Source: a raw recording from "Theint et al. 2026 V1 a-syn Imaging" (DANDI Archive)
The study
Thy1-jRGECO1a mice were injected in primary visual cortex (V1) with alpha-synuclein pre-formed fibrils, which seed aggregates in neurons, or with a control solution, then imaged awake through a cranial window over the following months, as a model of cortical pathology in Lewy body dementia.

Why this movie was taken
It is one of many recordings, of spontaneous activity or during drifting gratings, collected to compare neuronal activity between groups and over time. Here mouse 122, awake and head-fixed, faces a black screen 4 months after injection; no visual stimulus is listed. The file does not say whether it got fibrils or control. Upper layers of V1, depth not given. jRGECO1a is a red calcium indicator that brightens in neurons and their processes when they fire; it does not report aggregates. Left: fluorescence, fixed contrast. Right: same field, dF/F against each pixel's 30th percentile in the clip, smoothed, black 0% to white +60%; faint flickering grain is photon noise. Pixels 1.1 µm. The clip is a 59.6 s excerpt (600 of 3000 raw frames at 10 Hz), 4 averaged per frame (0.4 s), so single spikes are not resolved. Frames are rigidly aligned; motion in depth remains and bleaching is uncorrected. The view may be rotated or mirrored.

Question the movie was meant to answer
Which neurons or processes change in brightness without visual stimulation, how often, and are the changes isolated or shared?

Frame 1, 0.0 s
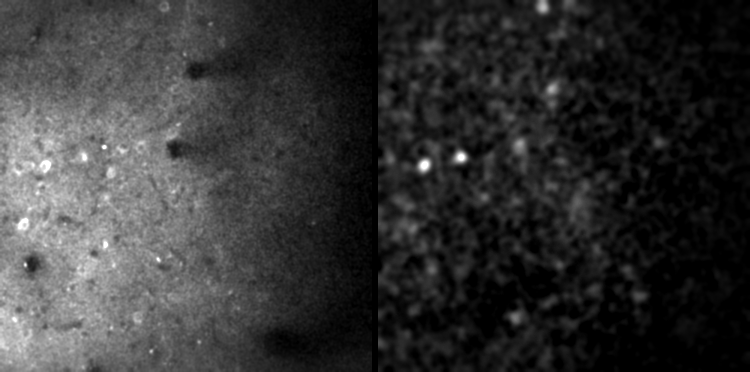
The field is upper-layer mouse V1, where Thy1 drives jRGECO1a mostly in excitatory neurons. When such a neuron spikes, voltage-gated channels admit calcium, and the indicator binds it and brightens within tens of milliseconds. In Thy1-jRGECO1a mice the signal then halves in about 0.15 s (measured under anaesthesia, PMC6181368), so a cell that stays bright for several 0.4 s frames is probably still firing. Several cell bodies appear as small rings because the indicator fills the cytoplasm and largely spares the nucleus. The haze between them is neuropil, the mesh of dendrites and axons, and the dark gaps are probably blood vessels, which lack indicator and shadow tissue beneath. Signal falls off across one side, so silence there is weak evidence of inactivity.

With a black screen, firing should come mainly from recurrent cortical input and behavioural state, and the clip asks whether it is sparse or shared.

Somatic activity is sparse now: two neighbouring structures, one a ring-shaped soma and the other a smaller compact body, are well above their own baselines, with a third soma raised at the field's edge and a few weaker spots. Another bright ring below them shows no clear rise, so its brightness probably reflects high expression or sustained calcium. The neuropil is modestly raised, about 7% above its baseline. One frame cannot tell whether the two neighbours are coupled or coincident.

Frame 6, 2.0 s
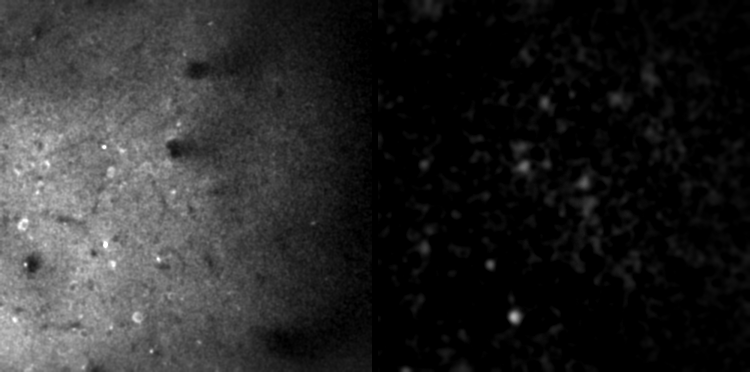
Activity passes between scattered neurons instead of recruiting the population together. The two neighbouring structures that were bright at the start fall in parallel, losing about a third of their rise in 0.4 s and more than half by 0.8 s. That is slower than jRGECO1a loses calcium, so both were probably still firing at a falling rate, not simply clearing calcium after one burst. The compact member then reaches baseline, while the ring-shaped soma is weakly raised again at 1.6 and 2.0 s. It stays in view as a dim ring, so focus drift alone is unlikely to explain its loss.

Others take their turn: a compact body close to the pair at 0.4–0.8 s, then a ring-shaped soma in the upper field and a small body near the lower edge at 0.8–1.2 s. A lower soma, only weakly raised at the start, brightens by 1.6 s and remains elevated now, joined by a fainter small body nearby. These staggered transients do not by themselves show that one cell drives the next.

The diffuse background also shifts, unevenly across the field; tissue motion could cause this, so it is weak evidence for shared neuropil activity.

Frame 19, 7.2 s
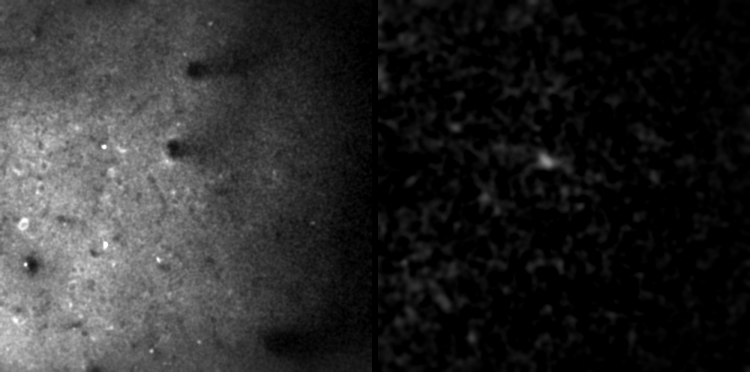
The network briefly becomes more co-active, then quiets. The lower soma's transient ends by 2.8 s, when a different soma at the field's edge, already rising at 2.4 s, is bright. At 3.6 s, three well-separated somata and another at the lower edge are elevated together, while the neuropil rises across much of the field.

The neuropil dips and rises again, higher, at 4.8 s, the peak of this interval. By then the middle soma has faded and another in the upper field is active. The ring-shaped soma from the starting pair, bright at 3.6 s and only half as raised at 4.0–4.4 s, flares again, so it fires in repeated bursts. The vessels and persistent cell bodies look much as before, so these rises are more likely shared synaptic and axonal activity than motion, perhaps from recurrent input or a change in arousal, though motion in depth is not excluded. They involve only a few visible somata, so this is not a population-wide burst.

By 5.6 s the neuropil is back near baseline, with one lower soma still raised. The spot now beside a vessel is doubtful: the vessel edge has changed and several rings and fine dark lines have faded, suggesting tissue movement.

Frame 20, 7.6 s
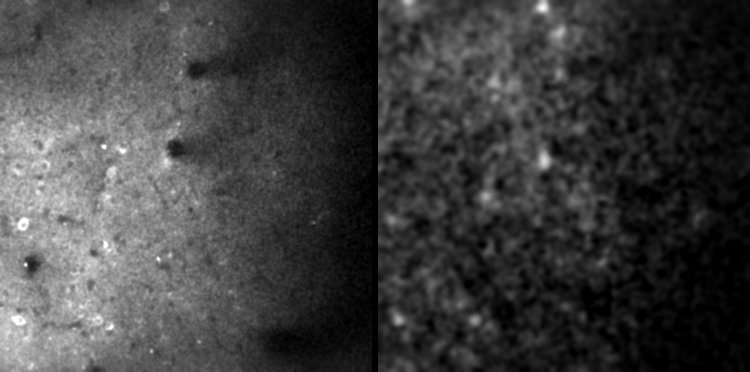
The tissue probably shifts briefly in depth, and a broad fluorescence rise of about 14% comes with it. Within 0.4 s several somata appear as crisp rings, including one at the upper edge and two low in the field, while the persistently bright ring regains its full outline. Calcium entry brightens a cell but would not sharpen so many outlines at once, so the animal probably moved.

Some activity may be mixed in. The upper-edge soma and the two lower ones stand above their own baselines, which simple refocusing need not produce, and the neuropil is raised over much of the field, most strongly in the upper part. Movement and arousal can alter V1 activity in awake mice, but in darkness excitatory neurons in upper V1 respond little to running (PMC5030095), and no behaviour is shown here. I would therefore not count this as a synchronous event unless the signals decay like calcium while the rings stay sharp. The vessel-side spot persists but changes shape, so it remains doubtful.

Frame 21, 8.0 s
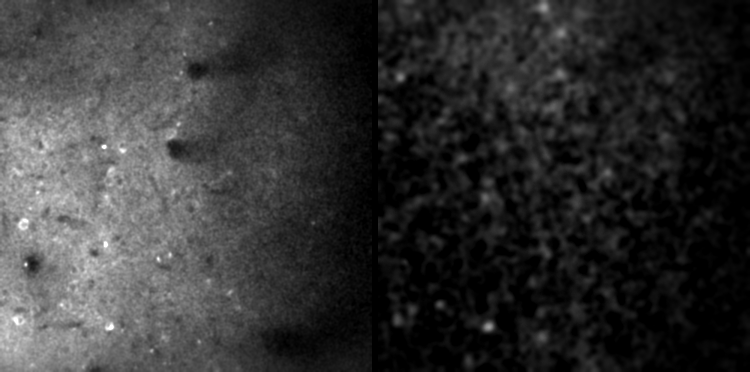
The tissue is probably still settling after a movement, and the broad rise at 7.6 s falls by more than half within 0.4 s. The neuropil remains about 5% above baseline, mostly in the upper part. The upper-edge soma fades to part of its rise and the vessel-side spot disappears.

The rings did not stay sharp while their signals fell: several vanish, the persistently bright ring becomes thin and broken, and other small rings and fine dark lines sharpen. Calcium clearance would dim neurons without exchanging the visible structures, so a depth shift explains much of this, though a fall of this speed is also what jRGECO1a would show if some shared activity had ended.

The lower signal also changes source: a ring-shaped soma drops out as its compact neighbour rises. The neighbour may be firing, but refocusing could produce the same exchange, so I would not count it yet.

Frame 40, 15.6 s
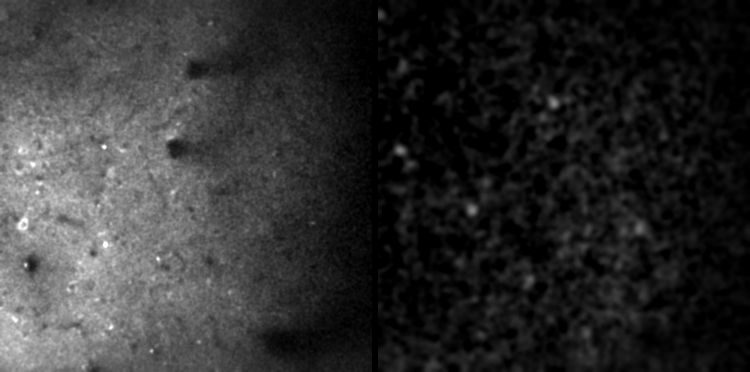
Individual neurons keep firing on their own schedules, but at 13.6 s several fire together as the neuropil rises. Small sources are raised at 9.2 s before the neuropil sinks to its lowest at 10.0 s. It brightens across much of the field at 12.0 s, along with a group near one edge and a central soma that recurs to 14.0 s.

At 13.6 s about seven scattered somata stand out within one 0.4 s frame. The strongest, a ring-shaped soma raised at 10.4 s, nearly doubles its brightness; an upper soma and a lower one rise with it. The neuropil then falls back and is below baseline by 14.4 s, yet these three remain raised, which favours local calcium entry over a field-wide brightness change. The strongest stays high for 0.8 s, longer than jRGECO1a needs to lose calcium, so it probably kept firing; it is weaker at 15.6 s. The upper soma is raised throughout 13.2–15.6 s. The lower one dips at 14.0 s and recovers at 14.4 s, suggesting a second burst.

The 12.0 and 13.6 s rises may reflect shared synaptic drive. By 15.6 s some lower rings have thinned, so depth has probably shifted slightly.

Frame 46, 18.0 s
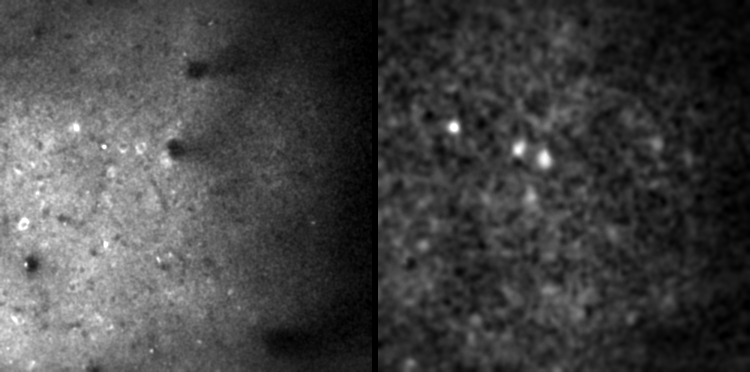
Spontaneous firing stays sparse until the end of this interval, when several neurons and the neuropil brighten together. The edge and upper somata active at 15.6 s stay raised at 16.0 s, then fade. An upper ring-shaped soma flares at 16.8 s and is almost gone by 17.2 s, consistent with a short burst, while the neuropil sits at its low.

The vessel-side spot then climbs from 17.2 s and a compact body from 17.6 s. At 18.0 s both are strong, a ring-shaped soma between them has joined, and neuropil rises over most of the field. The first two rises begin while fine dark lines are still sharp, so calcium entry probably contributes, perhaps through shared synaptic drive.

Refocusing probably adds to the last step: at 18.0 s some dark lines and small bodies fade as two neighbouring rings sharpen, only one of them clearly raised. The vessel-side spot remains doubtful, since a shifting vessel edge could unmask it.

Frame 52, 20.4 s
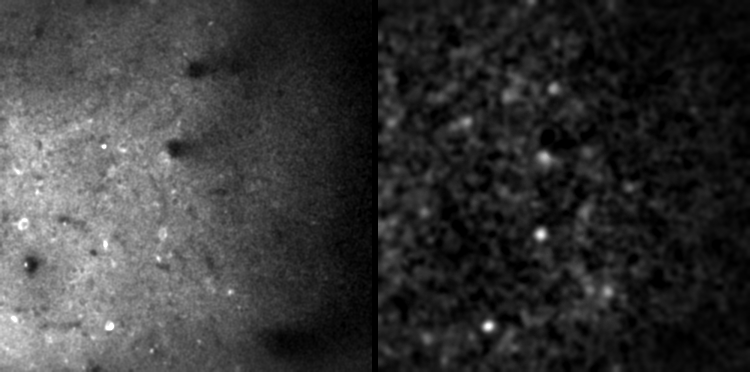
The population enters its longest co-active phase so far, while the tissue drifts to another depth. At 18.8 s neuropil is about 20% above baseline over much of the field while about ten scattered somata and small bodies stand out. The neuropil halves by 19.2 s but stays raised to 20.4 s, so this is sustained activity, not a single pulse.

The cells follow separate courses. The compact body fades over about 1.2 s, far slower than jRGECO1a loses calcium, so its firing probably tapered. Two lower neighbours are raised together from 19.2 to 20.0 s. A lower soma and a middle soma then brighten, and both remain raised at 20.4 s.

From 18.8 to 20.4 s the fine dark vessels and small rings change progressively, as a plane shift would cause: somata seen earlier drop out and others, including the middle soma and the two lower neighbours, come into view. Part of their rise is therefore refocusing. The neuropil behaves differently, rising before most of the shift and declining as it grows, so displacement alone does not explain it. Shared synaptic drive is probable, perhaps with movement.

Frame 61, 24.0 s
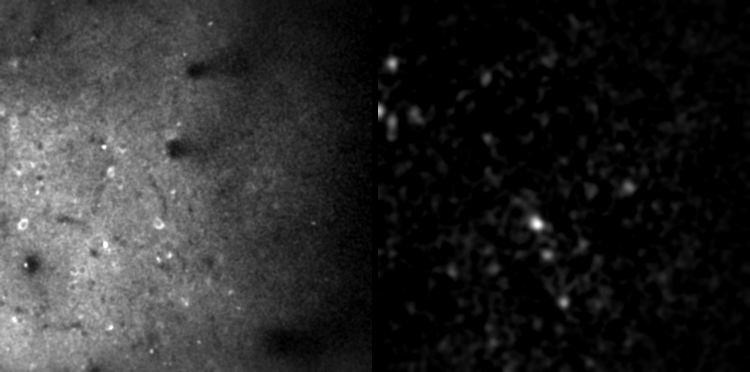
The tissue returns toward its earlier depth while a second wave of shared activity builds. The middle soma from 20.4 s peaks at 20.8 s and is gone by 21.6 s; the vessel-side spot also fades by 22.4 s as a fine dark line sharpens, so the return in depth probably adds to both losses. Neuropil, low at 20.8 s, climbs to about 13% above baseline at 22.0 s and stays high through 22.8 s. About ten scattered somata are raised in most frames from 21.6 to 23.2 s, with changing membership, so this is among the broadest co-activity here, though the moving plane also exchanges cells.

The clearest event is a round soma about one cell width from the earlier middle one. It rises weakly at 22.8 s, flares at 23.2 s, and remains strongly raised at 24.0 s. The nearby dark line stays visible throughout, and a signal held for 0.8 s outlasts the indicator's decay, so prolonged firing is likely. A small neighbour stays weakly raised from 22.8 s to 24.0 s, but coupling is unproven.

By 24.0 s neuropil is near its low, while an edge group remains raised, partly because rings there came into focus.

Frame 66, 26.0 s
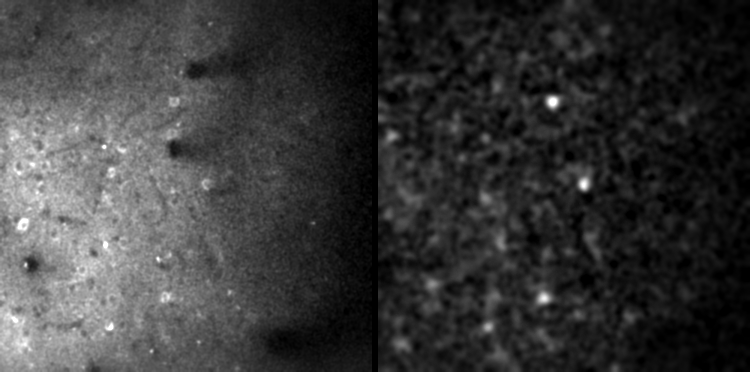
Spontaneous firing goes quiet, then returns in staggered bursts that build into broader activity. The round soma that flared at 23.2 s is near baseline by 24.4 s, but its ring disappears too, so a small depth shift may have hastened the loss. Neuropil stays low through 24.8 s.

At 25.2 s a compact body flares and has lost about half its rise by 25.6 s, while the bright spot beside it hardly changes; this local contrast favours a short burst that tapers over a few frames. A lower soma is raised from 25.2 to 25.6 s and mostly gone by 26.0 s.

Neuropil then climbs over much of the field from 25.2 to 26.0 s, and three widely separated ring-shaped somata stand out together at 26.0 s. Shared synaptic drive recruiting a few cells is plausible, since the persistent ring and several fine dark lines remain. However, the three rings and a thin oblique process all emerge within one frame, so refocusing could contribute; their decay will help tell.

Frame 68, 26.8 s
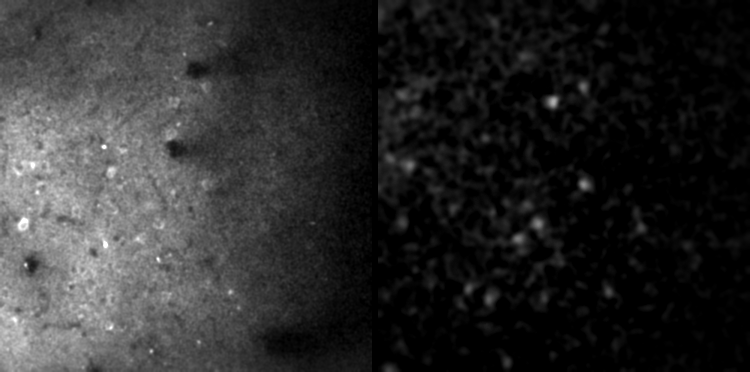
The shared phase ends from the background inward: neuropil falls first, while the three co-active somata stay active longer. By 26.4 s neuropil has dropped and the thin oblique process has gone, yet all three rings are still visible and strongly raised. That makes real firing in these cells more likely than I allowed at 26.0 s, since refocusing would be expected to affect rings and process together. Over the next 0.4 s they fade unequally: the lower soma is almost at baseline, while the upper and middle ones remain partly raised. jRGECO1a loses most of its signal within one frame of the last spike, so the difference probably reflects burst length.

The end of firing is not the whole story. All three rings have thinned by 26.8 s, while another ring emerges beside the upper vessel, so a small depth shift probably speeds the loss.

Two neighbouring bodies in the centre rise together at 26.8 s as neuropil nears its low. This could be a local burst, but one of them also comes into view as a ring, so refocusing could produce it.

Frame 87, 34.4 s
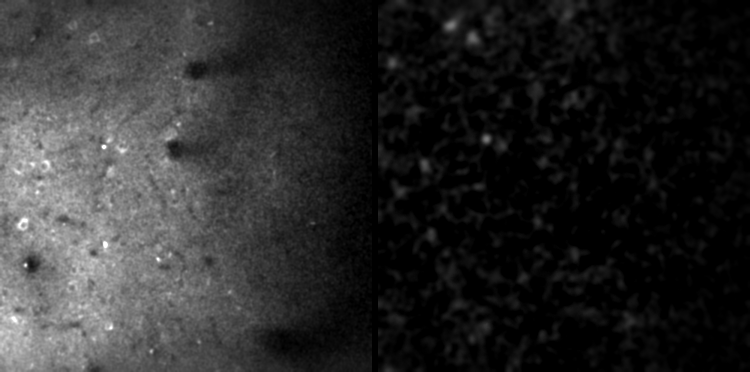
Neuropil and cell bodies separate clearly at first, then rise together. At 28.0 s neuropil rises across much of the field with almost no somata raised, and the two central bodies from 26.8 s are gone; by 29.2 s it falls to a low while three somata near the edge are active. The diffuse rise could be subthreshold-driven dendritic calcium or axons of unseen cells, though motion in depth remains possible.

Some neurons recur. A compact body beside a steady bright spot flares at 27.2 s, rises with a neighbour at 30.4 s, and weakly reappears at 34.4 s. The upper soma of the earlier co-active trio flares again at 32.8 s, and the middle one, already weakly raised then, peaks at 33.2 s as the upper one fades; the lower one stays near baseline. Two of the three therefore recur close together, but the full trio does not.

At 34.0 s neuropil rises to about 9% above baseline with five or six separated somata, led by an upper ring-shaped one. Within 0.4 s the neuropil and most of these cells are back near baseline. The plane changes little across that step, so a brief shared event is plausible. At 34.4 s the upper ring is still weakly raised, as is a second upper ring that recurred at 30.4 and 33.2 s.

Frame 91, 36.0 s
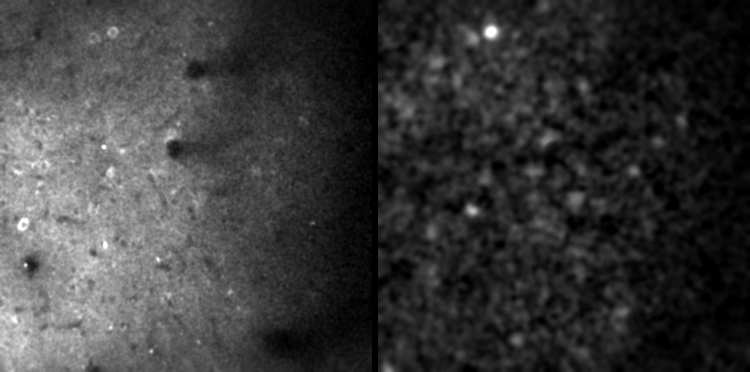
Neurons and neuropil become active together after a low. Neuropil is lowest at 34.8 s, then climbs from 35.2 s until it is raised over much of the field at 36.0 s, most clearly in the upper part.

A ring-shaped soma near the edge is raised at 35.2 and 35.6 s, rising in the same frame as the neuropil, and a soma between the two vessels is raised with it. Two touching rings on the dim side appear at 35.6 s and have mostly faded 0.4 s later, showing that cells there can be active despite the weak signal. A middle source rises at 35.6 s and persists. The strongest event is an upper soma, slightly raised at 35.6 s, that flares at 36.0 s. Its neighbour, one of the two rings from 34.4 s, is only weakly raised, so a strong local burst is more likely than refocusing alone.

The neuropil rise may reflect shared synaptic drive. However, the edge ring and a nearby small body fade from view by 36.0 s, so a depth shift may contribute.

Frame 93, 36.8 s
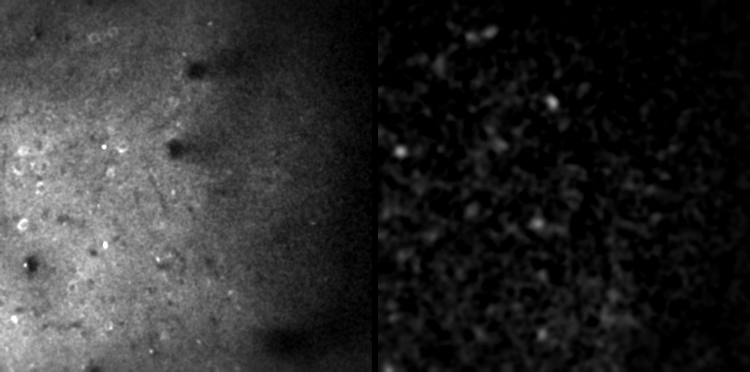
Two neighbouring upper neurons fire in overlapping bursts, then they and the neuropil go quiet. The soma that flared at 36.0 s is still strongly raised at 36.4 s, when its weakly raised neighbour flares too. The persistent ring and nearby small bodies look much the same across that step, so calcium entry explains the second flare better than refocusing. Shared input is plausible, but only the second of the pair was raised at 34.4 s, alongside a different upper ring, and a 0.4 s lag cannot show that one drives the other. A smaller source nearby and one beside the upper vessel rise only briefly at 36.4 s.

By 36.8 s neuropil has fallen most of the way toward baseline, the pair is much weaker, and the middle source has almost returned to baseline. Both of the pair's rings have thinned and the persistent ring is broken, so a small depth shift may hasten these losses. An edge soma and a ring between the two vessels rise as they come into view, so their firing is uncertain. A lower central body, faintly raised at 36.4 s, is a better candidate for a new burst.

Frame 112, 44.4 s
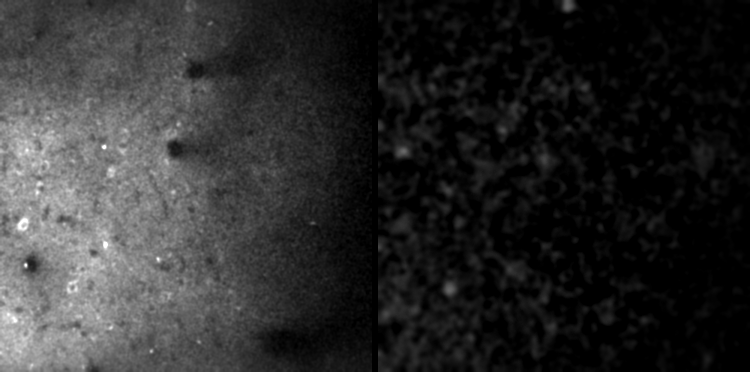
The background swells and sinks, and bursts are at times shared by several neurons. At 37.2 s the soma between the two vessels and an edge soma flare strongly, confirming that both were firing at 36.8 s. At 38.0 s neuropil rises over most of the field with only a few somata raised, which could reflect shared subthreshold or axonal calcium, then drops to a deep low at 38.4 s.

The broadest co-activity comes at 40.4 s: about ten scattered somata rise within one frame, led by a central ring-shaped soma and a lower round one, as neuropil rises about 9% above baseline. The neuropil falls at 40.8 s and returns at 41.2 s, but the central soma stays raised through both, so it follows its own course.

Neuropil reaches another low at 42.0 s, even on the dim side while fine dark lines stay sharp, so a field-wide brightness or depth change may add to reduced activity. At 42.4 s the two upper neighbours that overlapped at 36.4 s flare together again, each by more than 80%. One of them had been weakly raised since 41.2 s. This repeat makes shared input to the pair more likely. A soma near the edge recurs at 40.8 and 43.2 s, and by 44.4 s activity is sparse.

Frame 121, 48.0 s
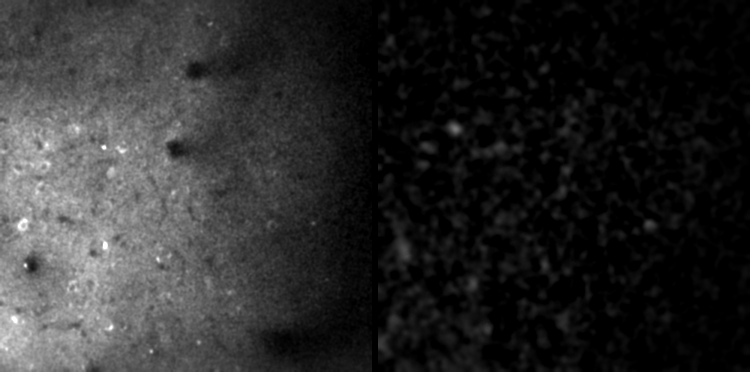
Firing here is sparse and staggered, with few cells active together and neuropil subsiding beneath them. The upper-edge soma from 44.4 s strengthens through 45.2 s as neuropil rises across much of the field, then is near baseline by 45.6–46.0 s, when another upper ring-shaped soma is raised. Modest shared drive with separate bursts on top is plausible. Neuropil is low by 46.4 s, yet several small central sources stand out, and different ones replace them by 46.8 s.

The strongest burst is on the dim side, where a small ring flares at 45.2 s to nearly twice its baseline, then stays raised at varying levels through 48.0 s. That is much longer than one jRGECO1a transient, so the cell probably kept firing in repeated bursts. It shows that the dim side is under-sampled, not silent. A lower soma near the edge behaves differently: raised at 46.8 s, strong as a ring at 47.2 s, and near baseline by 48.0 s, as a single short burst would be.

At 48.0 s an upper soma leads. Two neighbouring rings near the edge are visible but barely raised, so visibility alone still does not mean firing.

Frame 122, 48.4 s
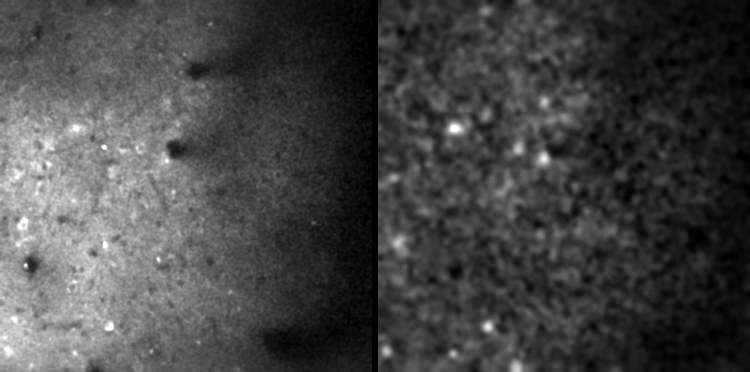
Neuropil and several scattered neurons brighten together within 0.4 s, and a movement in depth accompanies it. The neuropil goes from its low to about 17% above baseline over most of the field, including, weakly, part of the dim side. The two rings near the edge lose their outlines, the small dim-side ring disappears, and other rings and small dark gaps emerge, which calcium entry alone would not do. The exchange had already begun slightly at 48.0 s.

The upper soma is the best candidate for real firing: it led at 48.0 s, before the neuropil rose and when the shift was small, and now flares well above the surrounding neuropil, as a continuing burst would. A lower soma that was a partial, barely raised outline is now a full, raised ring, so firing and refocusing are mixed there. A ring near the vessel and a spot at the vessel's edge are less secure, because both come into view as that edge changes. Shared synaptic drive, perhaps with movement of the animal, is possible, but this is not yet a clear synchronous event.

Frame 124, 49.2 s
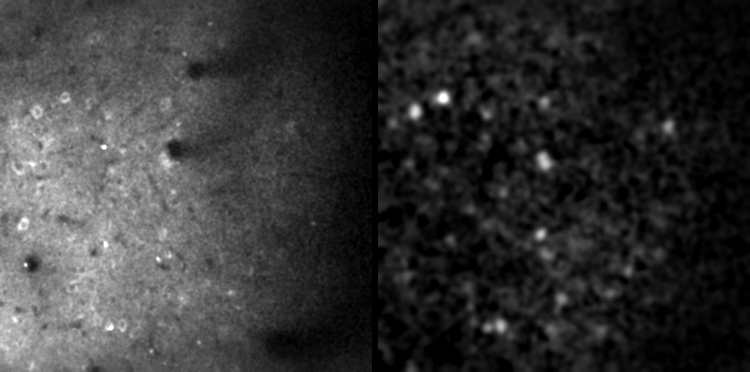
Firing passes to other neurons as the shared background rise fades. The upper soma that flared at 48.4 s loses about half its signal by 48.8 s and is near baseline by 49.2 s. Neuropil also falls, but at 49.2 s it is still about 7% above baseline. The plane stays displaced, with the newly visible rings and dark gaps still there. A change of depth by itself would hold the background up as long as the tissue stayed displaced, so part of the 48.4 s rise was probably shared activity that is now ending.

Close to that soma, an upper neuron rises at 48.8 s while its ring is still faint and strengthens by 49.2 s, when a neighbour becomes strongly raised. Bursts are plausible because both stand far above falling neuropil, but their rings also sharpen, so refocusing probably adds to them. A central source persists from 48.8 to 49.2 s, favouring local calcium entry, while a soma on the dim side appears only at 49.2 s.

Lower down, signal moves from one soma to an adjoining ring that has just come into view, an uncertain exchange. The spot at the vessel's edge persists but becomes more diffuse, so it remains doubtful.

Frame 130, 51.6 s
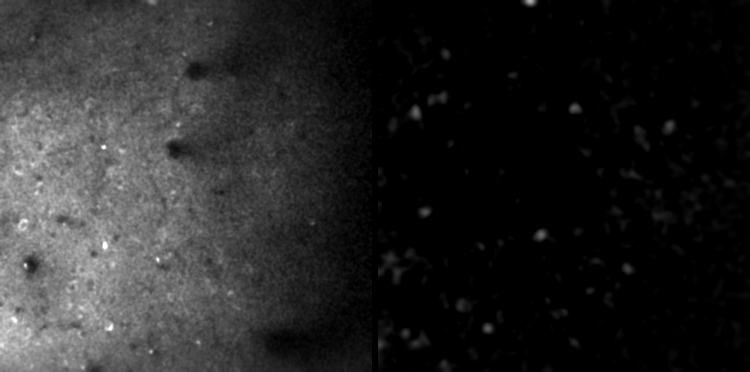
A brief background swell gives way to a few isolated bursts, after which the visible network becomes unusually quiet. Neuropil rises slightly at 49.6 s, then falls to baseline by 50.8 s and to a deep low at 51.6 s. The tissue has meanwhile settled at the displaced depth, so the earlier brightening was not simply a property of that plane. Of the two upper neighbours active at 49.2 s, one is near baseline by 49.6 s and the other by 50.0 s. Their rings vanish too, so lost focus probably adds to the end of firing.

The clearest burst is in a central soma that is raised at 49.2 s, dips, then flares at 50.0 and 50.4 s while neuropil falls. It is the middle soma seen at 20.4–20.8 s, when the plane was similarly displaced. Its signal persists more weakly through 51.6 s, far longer than jRGECO1a needs to lose calcium, so it probably fired further spikes. A lower soma and its small neighbour also peak at 50.0 s but fade sooner.

The final quiet probably reflects reduced shared drive, but several somata that fired repeatedly earlier are no longer in view, so their silence here is uninformative. A soma at the upper edge flares at 51.2 s and remains raised.

